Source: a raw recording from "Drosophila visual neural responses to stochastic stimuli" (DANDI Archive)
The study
The authors image neurons of the motion-detection circuit in the optic lobe of living fruit flies during visual stimulation, and alter ion channel expression in single cell types to ask how input timing affects speed tuning. T4 (light edges) and T5 (dark edges) are direction-selective; the amacrine cell CT1 is one inhibitory input to T4.

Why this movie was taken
It is one of many recordings comparing manipulated flies with genetic controls. By its label this female is a control: CT1 driver, no manipulation. T4 and T5 express GCaMP6f (brighter when calcium rises); two-photon, 930 nm excitation. Left: fluorescence. Right: dF/F against each pixel's 25th percentile, -34.3% (black) to +392.0% (white). The clip is the first 780 of 12762 raw frames, four averaged per frame: 195 frames, 0 to 59.69 s, assuming 13 Hz (a header says 3 Hz). Brief events are blurred. The session included sine-wave gratings, but stimulus times in this clip are not stored. Stored frames appear motion-corrected; black margins, jumps and bright edge bands may be artefacts, and stripes or uniform flicker are probably stray stimulus light. Scale and orientation unknown; the clip was not chosen for its content and may be uneventful.

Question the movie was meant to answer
Does calcium in T4 and T5 neurons change during the session, and if so where and when?

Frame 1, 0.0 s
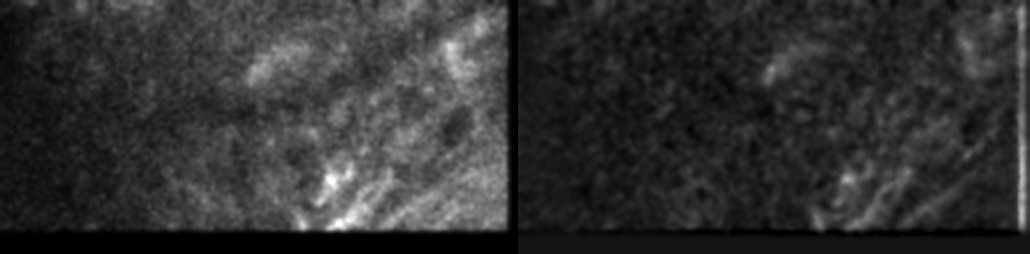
T4 and T5 neurons, expressing GCaMP6f, are the first direction-selective cells in the fly's ON and OFF motion pathways. From other work, T4 dendrites in medulla layer 10 compare excitation and inhibition arriving from neighbouring points in visual space, T5 dendrites do the same for dark edges in the lobula, and both send axons to the four direction-tuned layers of the lobula plate. CT1, a wide-field amacrine cell with nearly independent terminals in each column, contacts the null-direction side of both T4 and T5 dendrites (PMC7069908). The study alters channels in such inputs to test whether their timing sets speed tuning; in this control CT1 is intact, so responses should reflect normal circuitry.

At the start, the neuropil as a whole sits roughly a fifth above its resting level, so some diffuse calcium or background light is already present. Standing out from it are a few short neurite segments, oblique, roughly parallel strands, probably axon bundles or terminals, and an isolated elongated patch apart from them. These are also among the brightest structures in raw fluorescence, which fits ongoing activity, though a single frame cannot exclude a small displacement along bright, thin processes. The frame alone cannot identify the lobula plate layers, separate T4 from T5, or show whether a stimulus is on.

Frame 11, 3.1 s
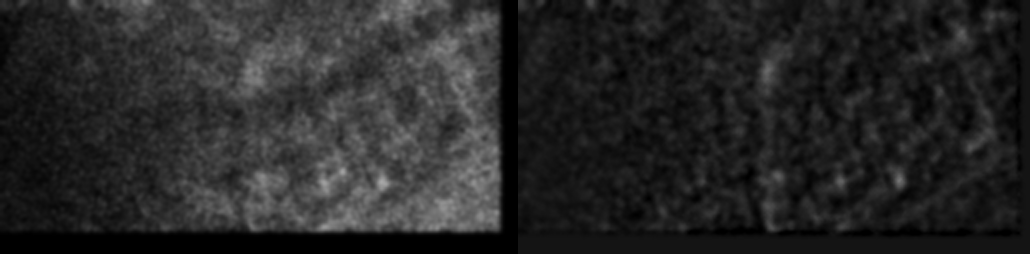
T4 and T5 calcium probably relaxes over these three seconds from the raised state in which the clip began. The neuropil falls from about 20% above rest to 7% by 1.2 s and near 4% by 3.1 s, and the bright oblique strands lose most of their excess within about a second, in both raw signal and dF/F. The isolated elongated patch outlasts them, is joined by a second patch beside it at 0.6–0.9 s, then dims to a small remnant at one end. Fading over a second or so would suit calcium being cleared after brief activity, since GCaMP6f itself decays within a few hundred milliseconds.

Movement is a weaker alternative. The image border shifts slightly, but the mottled texture and dark gaps of the neuropil keep their pattern throughout, so the same section stays in view. The faint straight line below the patch crosses the tissue without following any clear neurite, so it is probably not neural. One small spot among the former strands, possibly a terminal, is brighter by 2.5 s and remains so at 3.1 s, but this is too weak and local to call a visual response.

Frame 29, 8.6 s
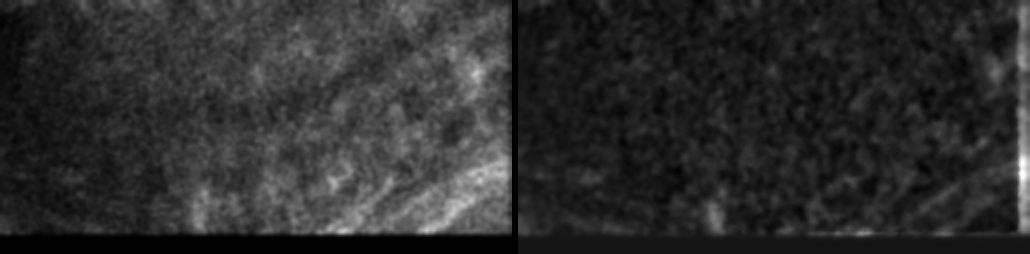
T4 and T5 neurons stay quiet until about 8 s, and then a local calcium rise probably begins. Until 7.7 s the neuropil stays near baseline, with only a few short segments and spots, possibly terminals, weakly raised. The spot noted at 2.5 s persists for several seconds, and two more stand out from about 5 s, beside the dark band crossing the neuropil.

From 8.3 s a short patch brightens at the tissue margin, and the oblique strands brighten with it, by about a quarter at 8.6 s while the neuropil gains only about a tenth. The patch lies on the opposite side of the dark band from the elongated patch seen at the start, so it is a different structure, perhaps another cell's terminal. The image border jumps at this moment, but the texture of the surrounding neuropil is unchanged, which favours activity within the same section over a new one coming into focus. The strands were already bright in raw fluorescence, so their high baseline makes the rise look modest in dF/F.

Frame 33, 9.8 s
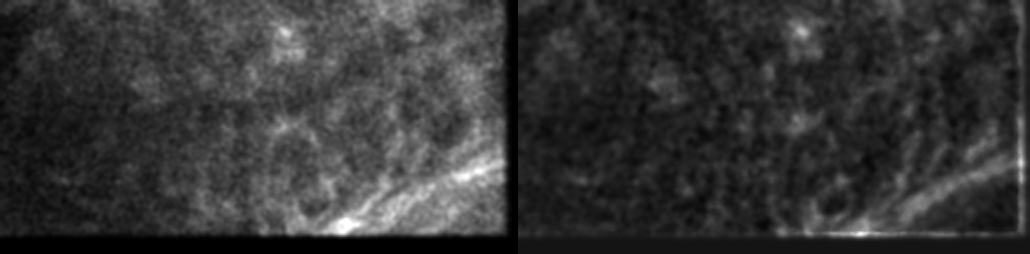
T4 and T5 calcium is probably rising in several places at once, most strongly in the oblique strands. Between 8.6 and 9.8 s the strands sharpen into one line and thicken into a broad bundle, going from about a quarter to nearly double their resting fluorescence, while the median neuropil gains under a third. Strands that lead and exceed the rest suit activity in a bundle of axons near one side of the map. The mottled neuropil beneath keeps its pattern, so a new focal section is a poor explanation. Three of five other flies, apparently under the same protocol, also begin to brighten near 9 s, which points to a visual stimulus.

Elsewhere, the patch at the tissue margin shrinks and is gone by about 9.5 s. Beside it, a thin curved process, probably a neurite, appears in segments from 8.9 s, is clearest at 9.2 s, then largely fades, and a ring of neuropil emerges around a dark gap. A compact spot deeper in the neuropil, possibly a terminal, appears at 9.2 s and is strong by 9.8 s in both raw fluorescence and dF/F, which fits local calcium entry.

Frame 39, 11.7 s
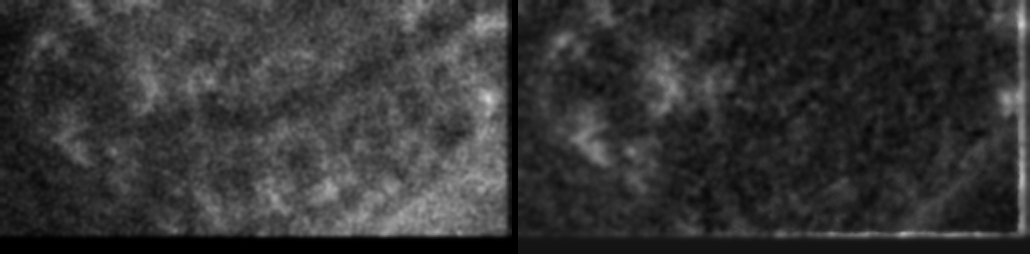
T4 and T5 activity moves away from the oblique strands and towards the dimmer neuropil at the tissue margin. The broad bundle falls from about double its resting fluorescence at 10.2 s to about a third above rest by 11.7 s, thinning and splaying into fine strands as it dims, perhaps because individual axons fall at different times. The ring around the dark gap breaks up over the same period. The neuropil texture stays the same, so this is better read as one group of cells going quiet while another becomes active than as a changing focal section.

The compact spot flagged at 9.8 s weakens from 10.2 s and is gone by 11.1 s, as expected for a brief calcium transient in a terminal.

Away from the bundle, in dimmer neuropil, one patch persists from 9.8 s and widens into a branched shape, while a long thin neurite nearby shows at 11.1–11.4 s and then fades. A bright spot appears near the margin at 11.4 s, and broader patches follow at 11.7 s. Low baseline fluorescence there exaggerates their dF/F, but they are also visible in raw signal.

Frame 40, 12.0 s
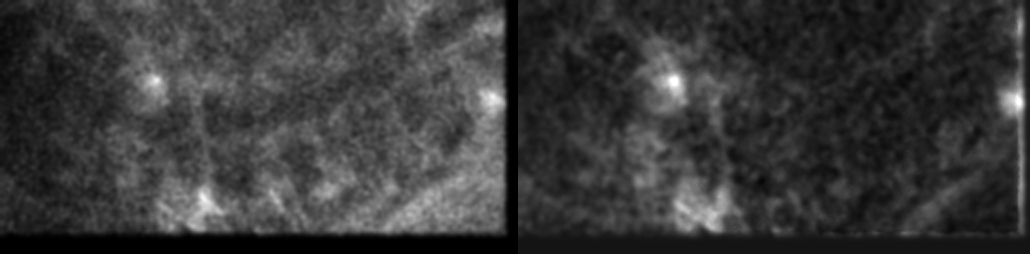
A wave of T4 and T5 activity probably starts to cross the neuropil, lighting different neurites in turn within single 0.3 s steps. Across the dimmer neuropil, the patches nearest the tissue margin fade. An irregular patch farther in gives way to a compact bright spot on a rounder, fainter halo, possibly a terminal swelling. Below it, a cluster of short, branched segments appears, with a thin neurite running from near the spot toward it, while the oblique strands sharpen again. Lobula plate terminals form a map of visual space, so a moving stimulus would light neighbouring cells one after another in this way.

The texture of the unlit neuropil does not change, and all five other flies also brighten at about 12 s, including one that had been silent until 10.8 s. Chance movement of each brain could not be so synchronised. A second spot, beside the image border, stays in place and strengthens, although edge artefacts lie close by. The median neuropil is now about 30% above rest, so a diffuse rise accompanies the local ones; part of it could be stray stimulus light.

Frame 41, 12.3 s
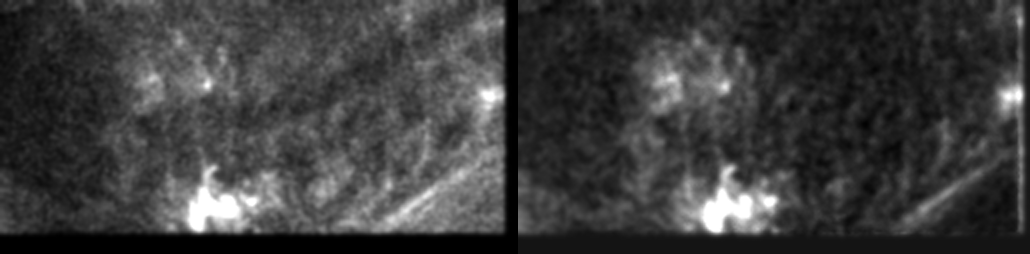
A compact, lobed cluster of T4 or T5 neurites near the tissue margin brightens abruptly, most probably because calcium enters its terminals as the wave of activity reaches them. Within 0.3 s the cluster goes from faint, branched segments to swollen lobes with a short, curved process, reaching the top of the display range in both raw fluorescence and dF/F. GCaMP6f can rise several-fold this fast.

One earlier branch overlaps the bright core, another does not brighten, and some lobes occupy formerly dark neuropil. This fits several cells, each with its own terminal, being recruited at slightly different times. At the same time the compact spot and halo break into weaker patches, while the oblique strands narrow into a sharp line. A strongly labelled structure entering focus is less likely, because the neuropil away from the cluster keeps its texture in this step. Other flies show a bright cluster at nearly the same moment, which supports a response to the stimulus. The spot beside the border persists, and the median neuropil stays about a third above rest.

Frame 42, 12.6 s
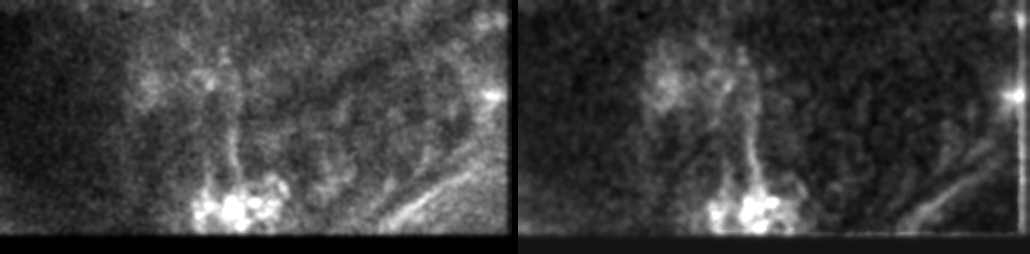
The bright cluster now looks like part of a neuron's arbor, with a thin neurite running from its lobes toward the dimmer patches deeper in the neuropil. This fits a T4 or T5 axon joining its terminal boutons, though a dendritic arbor would look similar. A shorter, fainter process rises from the cluster's other side, so more than one cell may contribute.

The change from 12.3 s suggests that activity has passed to neighbouring cells. The short curved process is gone, the fused lobes give way to smaller, separate ones, and the brightest core lies farther along the margin. One neuron could not rearrange its lobes within 0.3 s, but one set of terminals dimming while the next fills with calcium would produce this. The unlit neuropil keeps its texture, so a new focal section is a weaker explanation. The oblique line also broadens into at least two strands.

The deeper patches persist weakly, and the median neuropil remains about a third above rest, so strong local responses sit on a diffuse rise.

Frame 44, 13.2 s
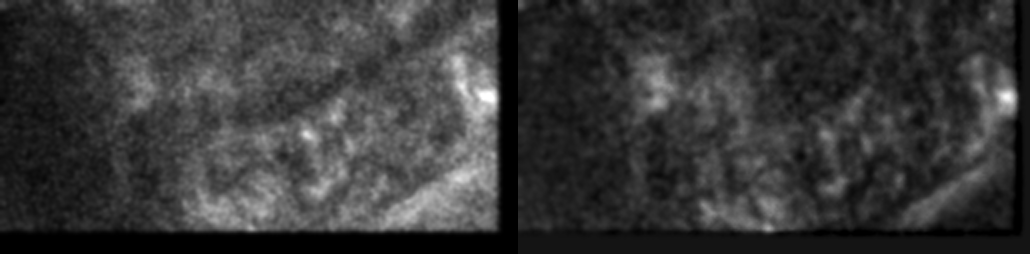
The T4 and T5 neurites in the bright cluster lose their strong signal within about 0.6 s, as calcium probably falls behind the advancing wave. By 12.9 s the saturated lobes have become a dimmer mesh of finer branches, while the attached thin neurite remains visible in place, with a second thin neurite beside it. GCaMP6f can decay this fast. The shaft outlasting its lobes suggests that it belongs to a cell recruited slightly later, or that its calcium clears more slowly.

At 13.2 s the neurites disappear, the oblique strands broaden and blur, and new spots and short segments emerge in the central neuropil, so activity has moved deeper into the map. The image border jumps inward here, but the tissue shifts with it by the same amount, so the jump comes from image alignment and not from the brain moving. The spot beside the border now joins a curved neurite. It and the deeper patch survive, which suits sustained local calcium. The median neuropil stays about a third above rest.

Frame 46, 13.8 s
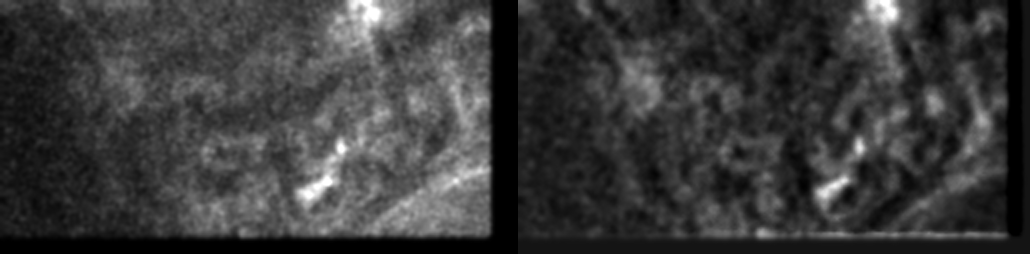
The wave of T4 and T5 activity has now reached the central neuropil, where one short neurite segment makes a good case for a local calcium rise. It brightens at 13.5 s and again by 13.8 s in both raw fluorescence and dF/F, with a compact spot beside it, perhaps boutons of one terminal. The border and the tissue shift together, as image alignment would move them, and the neuropil keeps its texture, so a change of depth is unlikely.

The surroundings respond in turn. By 13.5 s a very bright cluster appears at the edge of the imaged field, a branched process emerges near the spot, and the oblique bundle narrows to a line. By 13.8 s that process has largely faded, a new patch has appeared nearby, and the cluster shows a thin shaft. The spot beside the border fades. Since 11.7 s the centre of activity has travelled from the dim margin across much of the neuropil, in the same direction as in other flies, which suits a moving stimulus crossing the retinotopic map. The median neuropil is 35–40% above rest, so local responses are accompanied by a broad rise.

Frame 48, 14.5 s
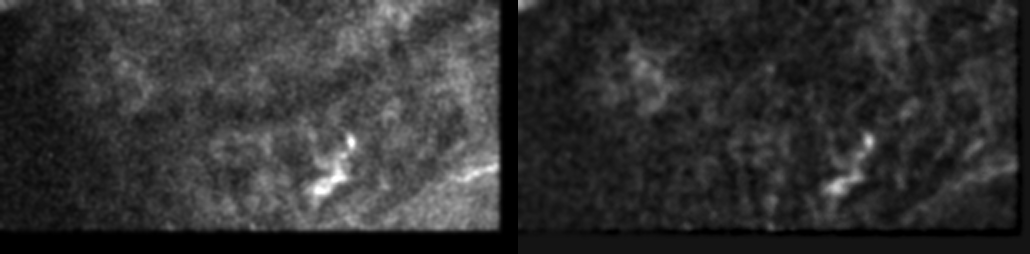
One neurite in the central neuropil keeps a raised calcium signal, while the other T4 and T5 structures that appeared with it mostly fade. By 14.2 s its segment and neighbouring spot, separate at first, are linked by a bright bridge, and by 14.5 s they form one thin zigzag. This supports the earlier guess that they belong to one process, perhaps an axon with boutons. Its signal has now lasted about a second, with only a slight fall in dF/F, which suits sustained calcium entry in that cell after the wave has passed.

The bright cluster at the field's edge loses its saturated core by 14.2 s and is almost gone by 14.5 s, a speed calcium clearance could match. The oblique strands simultaneously sharpen into one line. The neurite, strands and border shift together, so the sideways displacement comes from image alignment, and the unchanged texture of the neuropil argues against a change of depth. The broad rise is now subsiding, from about 38% above rest at 13.5 s to about 23% at 14.5 s.

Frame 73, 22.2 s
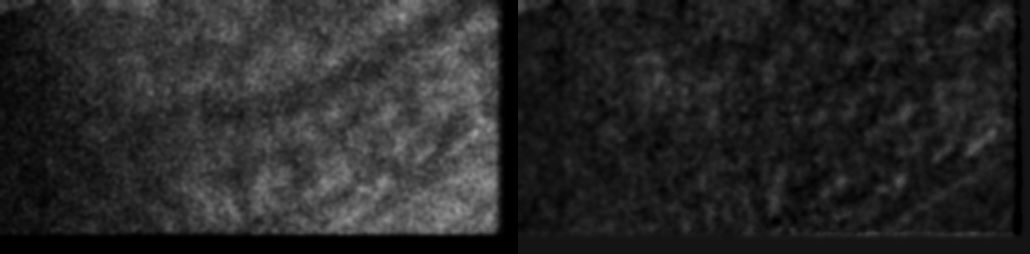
The T4 and T5 neuropil returns towards baseline over these eight seconds, but a few single neurites stay active or become active on their own. The zigzag neurite dims in place, losing more than half its signal by 16.0 s. A compact spot, perhaps a bouton or a neurite seen end-on, switches on between 15.4 and 15.7 s farther along the same line, joined to it by a faint beaded trail. The spot stays near its peak until about 18.2 s, dips at 19.1–19.4 s, recovers at 19.7 s and is gone by 21.5 s. A fast onset, a plateau and a second rise in one place suit repeated calcium entry better than slow focus drift, and the neuropil texture does not change.

A curved neurite beside the dark gap is visible from 17.2 s, a kinked neurite appears by the oblique strands at 20.0 s, and by 22.2 s nearly all of these have faded. A diffuse rise of 15–20% lasts until about 20 s. Part of it is as large in the dimmest tissue as elsewhere, which suggests stray stimulus light; the single neurites stand well above that.

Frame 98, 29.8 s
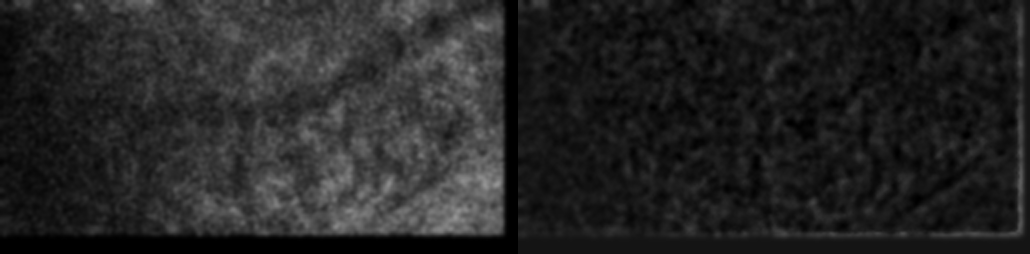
T4 and T5 neurites respond in sequence again, beginning near the tissue margin and moving deeper into the neuropil. A patch flickers on the dark band at 23.7 s and faint patches light the dim neuropil at 24.0 s. By 24.3 s a lobed cluster like that of 12.3–12.6 s, in the same place, is nearly saturated. Its brightest part advances along the margin as it dims through 25.2 s. At 25.5–25.8 s a group deeper in lights up, with a separate spot across the dark band by 25.8 s; the group includes a zigzag with its neighbouring spot in the same place and shape as at 14.5 s. Two weak patches flare on either side of the dark band at 27.1 s, and the tissue is at baseline by 28 s.

The same neurites lighting twice, 11–12 s apart, in a section whose texture and dark band stay constant, is strong evidence for calcium. Four of five other flies brighten at 23.5–26.5 s with activity travelling the same way, so a shared moving stimulus is the likely cause. The curved process by the border lasts until 28.6 s but may partly be an edge artefact.

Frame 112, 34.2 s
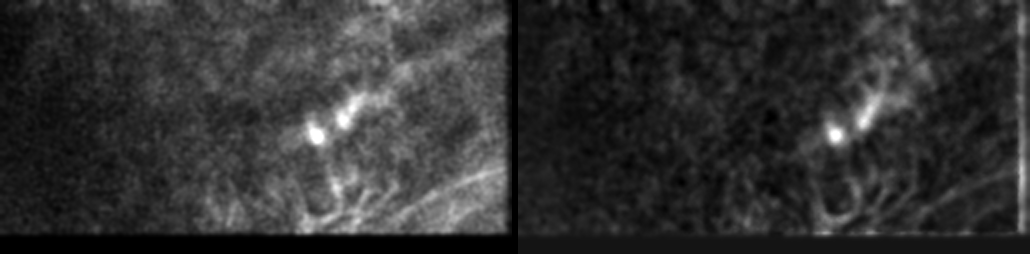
The T4 and T5 neuropil stays near baseline until about 32.6 s, apart from small spots at 30.2–31.1 s, and then a new response probably begins in the oblique strands. The strands are about 20% above rest at 32.9 s, before the neuropil has changed, and about 50% above at 33.5 s, in both raw fluorescence and dF/F. A diffuse patch spreads over the dark band at 33.8 s, when the image also blurs briefly. By 34.2 s the strands are fainter, and a U-shaped process with fine side branches has appeared beside them.

At the same time, a compact spot and a thick stem that fans into thinner branches emerge along the line of the dark band, nearly saturated where they are thickest. This looks like a neurite dividing into an arbor, perhaps with a bouton beside it. Calcium entry could raise GCaMP6f this quickly. Bright processes crossing the dark band need not mean a new section, because the neuropil around them keeps its texture, and other flies begin to brighten at 33–34 s too. The median neuropil is about 20% above rest by 34.2 s.

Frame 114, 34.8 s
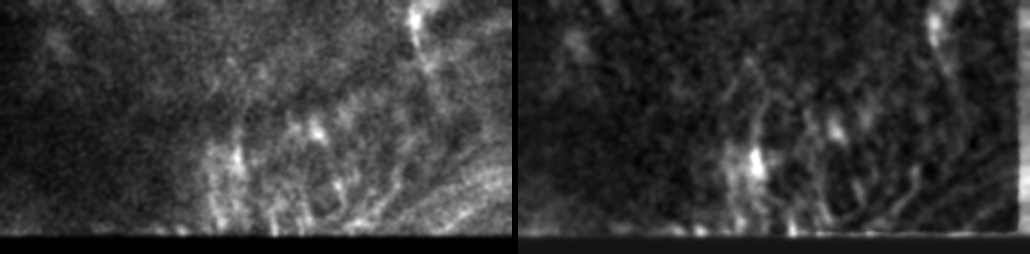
T4 and T5 activity probably passes from the stem to neighbouring neurites nearer the dim side of the neuropil, and the compact spot beside the stem shows a change that fits real calcium decay. The spot stays nearly saturated at 34.5 s while the stem dims, then falls sharply in place by 34.8 s. The border and the side arm of the U-shaped process hardly move in that second step, and GCaMP6f can decay this fast, so a bouton going quiet is plausible.

By 34.8 s a group of roughly parallel neurites, perhaps neighbouring axons or branches, has appeared beside the U, one with a saturated segment that continues into a thin process. The base of the U has faded, and the oblique strands have become more diffuse. Elsewhere, a beaded process emerges at 34.5 s and lengthens by 34.8 s, with a faint patch in the dimmer neuropil. Successive activation of different cells explains these changes better than a depth change, because most of the surrounding texture stays the same. Activity is brightest in these groups, with the median neuropil about 20% above rest.

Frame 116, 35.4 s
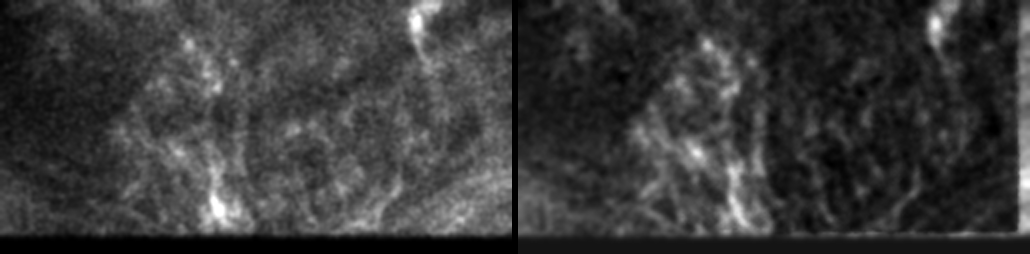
T4 and T5 activity continues across the neuropil, so a compact group of neurites gives way to an open, branching network nearer the dim tissue margin. At 35.1 s the parallel neurites merge into a lobed cluster, with a side lobe reaching outward and separate spots, perhaps boutons, farther along. By 35.4 s the lobes have become a mesh of thin processes spreading farther outward and enclosing dark gaps, while the thick base stays bright in raw fluorescence. The formerly saturated segment fades to a weak strand, and the compact spot breaks into faint patches.

Successive recruitment of neighbouring cells explains why the lobes are replaced and not simply dimmed in place. Since 33.8 s the centre of activity has travelled from beside the dark band to the dim side, opposite to the course taken at 24.0–25.5 s. All five other flies brighten at the same time and their activity runs the same way, which strongly suggests a stimulus moving in the reverse direction across the retinotopic map. The neuropil texture is mostly unchanged. The median neuropil reaches about 26% above rest at 35.1 s.

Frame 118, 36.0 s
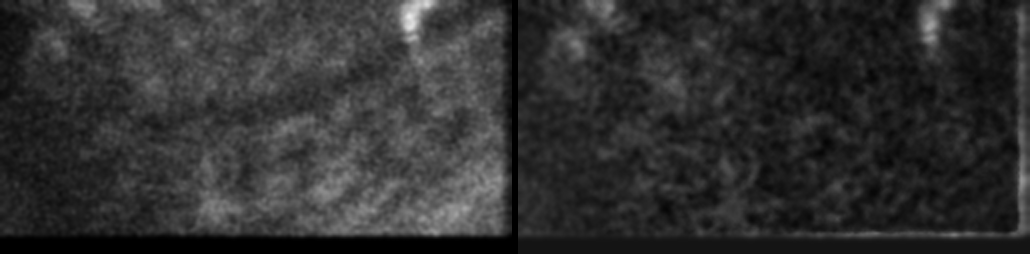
The T4 or T5 neurites forming the open network lose most of their fluorescence within 0.6 s, most probably through falling calcium as the response ends. By 35.7 s the mesh has faded while the thick base, a short side segment and a few spots dim roughly in place. The border and neurites across the neuropil hardly shift in this step, and GCaMP6f can decay this fast. The thinnest branches may drop out first because they start dimmer.

The bright structure at the far edge of the field behaves differently: its thin process is longer and clearer at 35.7 s, which could be calcium spreading along the shaft. By 36.0 s the shaft is nearly gone but the compact head remains. The border jumps and fine detail blurs at 36.0 s; the tissue moves with the border, so most of the jump comes from image alignment. New diffuse patches appear near the tissue margin, which fits activity ending at that side of the map. Other flies also fall back at 35.5–36.5 s, and the median neuropil drops from about 21% above rest at 35.4 s to 15% at 36.0 s.

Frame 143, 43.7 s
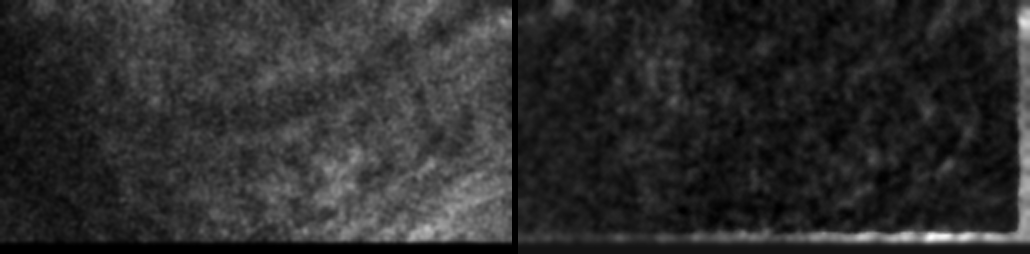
The T4 and T5 neuropil returns to a quiet, near-baseline state, with only weak local signals in a few neurites. The bright structure at the far edge is gone by 37.2 s, when a spot and a short branched process, perhaps parts of different arbors, stand out briefly. They too have largely faded by 38.5 s. A faint, interrupted neurite then shows in the central neuropil at 38.8–40.0 s and is lost by 41.2 s. The neuropil texture now changes gradually, so slow drift of the focal plane is real here and could account for some of this turnover, though brief calcium rises are possible.

The better activity candidate is a short curved neurite beside the oblique strands. Barely visible at 40.0 s, it brightens in place, is brightest at 41.8 s and still long at 42.5 s, and shrinks to a short segment by 43.7 s. Modest calcium entry could explain this, but so could the focus drift. The strands stay bright in raw fluorescence yet near baseline in dF/F, so their resting labelling is strong even when they are not active. No response is shared across the tissue.

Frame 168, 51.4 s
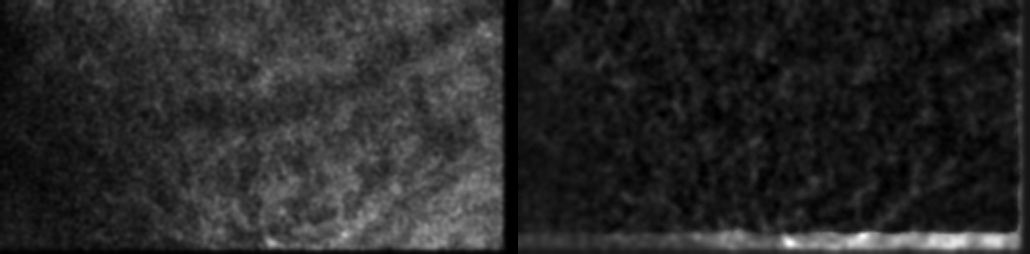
T4 and T5 neurons remain near baseline for most of this interval, with a weak response at 46–48 s that is probably visual. By 46.2 s, several compact spots, possibly boutons, stand out along both sides of the dark band. One lies where a faint patch was already visible at 44.9 s, so brightening in place is plausible. They are gone by 46.8 s. At 47.1–47.4 s a fan of fine processes brightens near the edge of the field, most strongly at its base, with a separate patch across the neuropil. The fan's signal then shifts towards the dim margin by 48.0 s, and both have faded by 48.9 s.

Three of five other flies respond strongly at the same time with activity travelling the same way, so these weak signals are probably the same response. It may look small because the neuropil texture has drifted farthest from its earlier pattern here, suggesting that the plane has partly left the responding cells. The curved neurite beside the oblique strands fades without recovering. By 51.4 s only faint strands remain; the bright edge band probably reflects newly exposed tissue with an artificially low baseline.

